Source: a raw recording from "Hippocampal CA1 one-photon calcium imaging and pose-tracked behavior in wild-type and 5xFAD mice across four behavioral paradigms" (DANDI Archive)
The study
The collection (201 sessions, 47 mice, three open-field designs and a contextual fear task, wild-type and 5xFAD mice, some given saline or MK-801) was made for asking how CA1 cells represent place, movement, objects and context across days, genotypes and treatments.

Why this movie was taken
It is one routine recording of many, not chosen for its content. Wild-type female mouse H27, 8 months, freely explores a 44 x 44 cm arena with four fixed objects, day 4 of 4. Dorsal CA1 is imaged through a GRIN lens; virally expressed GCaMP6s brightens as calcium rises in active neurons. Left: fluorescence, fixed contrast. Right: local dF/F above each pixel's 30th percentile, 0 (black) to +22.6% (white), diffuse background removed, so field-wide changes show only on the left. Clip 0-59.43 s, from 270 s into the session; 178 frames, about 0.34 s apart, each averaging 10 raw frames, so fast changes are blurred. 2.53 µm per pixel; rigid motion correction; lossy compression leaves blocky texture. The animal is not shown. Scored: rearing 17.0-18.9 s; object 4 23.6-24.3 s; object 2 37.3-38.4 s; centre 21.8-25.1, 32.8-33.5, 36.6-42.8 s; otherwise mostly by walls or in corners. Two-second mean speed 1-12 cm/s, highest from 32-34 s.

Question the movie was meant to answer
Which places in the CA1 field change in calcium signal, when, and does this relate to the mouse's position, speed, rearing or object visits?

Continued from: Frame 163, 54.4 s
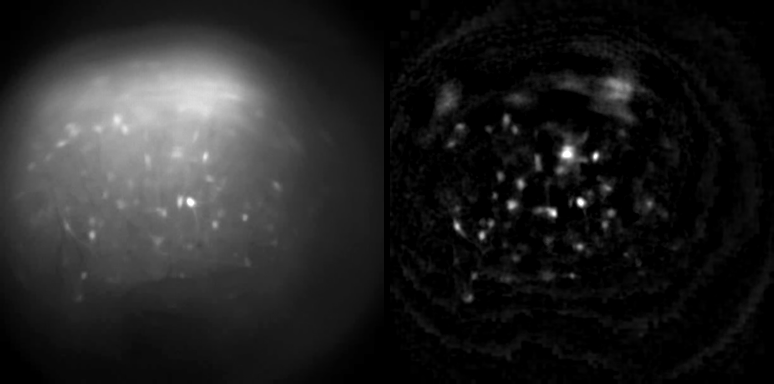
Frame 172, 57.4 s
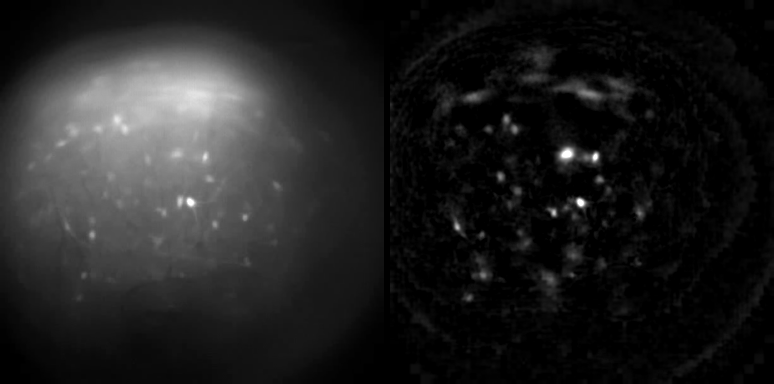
The CA1 neuron above the central pair keeps its calcium high for about three seconds after its abrupt onset, so repeated bursts are likelier than one decaying burst, although the display ceiling hides small declines. Its core is largest around 55.1 to 55.4 s. The upper arms have faded by 55.1 s and the glow below it by 57.1 s. Thin dendrites can clear calcium faster than somata, but fading neuropil or a focus change could look the same. A faint bridge toward the small neighbour lasts to 57.1 s and could be a process or a third source.

The pair's left member brightens at 55.4 to 55.7 s, then fades while the right soma persists, consistent with a separate short burst. The source to their lower left also declines, as do two cells farther left.

The upper patches reshape into narrow bands and blurred lower patches emerge by 57.1 s, so tissue or focus shift probably mixes with activity. No scored rear, object visit or centre entry explains this turnover.

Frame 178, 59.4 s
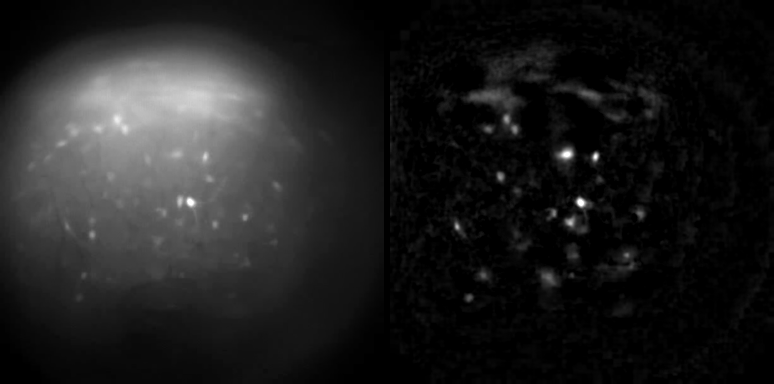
A CA1 neuron just below the central pair fires a burst while older signals wane. Its site shows only a faint haze at 58.1 s, a compact bright core from 58.4 to 58.8 s and a signal down by about a quarter at 59.4 s, fitting rapid calcium entry followed by the first part of clearance; the clip ends before its length is known. The surrounding haze was probably scattered light or neuropil. The pair's right soma holds steady, so displacement of the pair is unlikely to explain the new source.

The neuron above the pair is down by only about a fifth five seconds after onset, and the mouse has stayed in the corner since then, so continued firing at one place is possible. The bridge to its small neighbour has gone, while both somata persist. The source to the pair's lower left fades.

Blurred lower patches strengthen near 58.4 to 58.8 s, then ease, while an upper-left band broadens. The field-wide glow has sunk back as the mouse slows to about 2 cm/s, again following movement rather than any one group of cells.

No rear, object visit or centre entry accompanies this burst. Across the minute, cells turned over with and without scored events, which leaves place or object coding untested without position maps and repeated visits.

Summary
Dorsal CA1 works through sparse firing: a few neurons burst while most stay quiet, and GCaMP6s reports the calcium entry as a brightening that outlasts the spikes. Over this minute the active set kept changing. Two lower-middle cells led at 0 s and faded, then a neighbour peaked at 7.4 s and declined for about ten seconds. A column below centre lit in staggered order at 19.5-21.2 s, and its top cell outlasted the others to 24.5 s. A blurred upper-left source stayed near ceiling from about 28 to 32 s. The right soma of the central pair was raised from about 30 s to the end. A lower neuron fired in two steps at 47.3 and 48.7-49.7 s, and one above the pair switched on at 54.1-54.4 s and remained high. Several cells returned: that lower neuron had fired at 8-9 and 21 s, and a cell lit at the rear's start also fired near 6 and 45 s. Separately, diffuse fluorescence across the field rose by 11-13% around the rear and both fast runs (32 and 52 s). A real focus change, shown by clearer vessels, is best supported at 43-51 s, and it probably inflates the number of sharp sources then.

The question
Partly. Compact cells across the middle and lower field turned over within seconds, while broader upper patches often changed more slowly. Single cells show no established behavioural link: of 110 bright sites, 8 followed two-second speed better than nearly all time-shifted comparisons, about what chance gives. Cells changed around the rear, centre entry, object 4 and object 2, but several were active beforehand or fired again without the event. Each object was visited at most once and position was not shown, so place and chance cannot be separated; the lower neuron's plateau and the late upper neuron each coincided with one corner stay (46.2-51.4 and from 54.2 s). Speed does relate to the field-wide raw signal: the rank correlation over thirty bins is 0.80, above every time-shifted comparison. It is also positive in an earlier day of this mouse (0.42) and in two other mice (0.83 and 0.53). This could be pooled neuropil and out-of-focus calcium, but blood volume, light path or focus could also follow movement. Background in such imaging is usually attributed to out-of-focus cells, haemodynamics and motion, while in striatum it carried network activity (PMC6338468).

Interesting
1. The field-wide glow followed speed while the bright cells mostly did not. It could be summed neuropil activity that rises with locomotion, or a haemodynamic or optical effect. I am fairly sure of the correlation, unsure of the cause. Test by imaging a calcium-independent fluorophore in a second channel (a dual-colour miniscope exists, PMC12219470) with head acceleration.

2. The central pair's right soma became persistently raised, with branching processes at 29.5-33 s. It could be an interneuron with in-plane dendrites, since the CAG promoter is not restricted to pyramidal cells and over half of CA1 parvalbumin and somatostatin interneurons in one study were more active at higher speed (PMC10808551), or a cell brought into better focus. Its raw signal saturates from about 29.5 s, so its size cannot be judged. Confidence is low for cell type. Test with lower gain, focus-tracked imaging and post hoc labelling.

3. A far-left process, faint earlier, sharpened at 43.6-48 s and appeared joined to a line curving below the cells. It could be a dendrite or an axon bundle. I favour focus shift, moderately, because vessels gained contrast by about 14% over the same seconds. Test against a vessel label and a calcium-independent fluorophore.

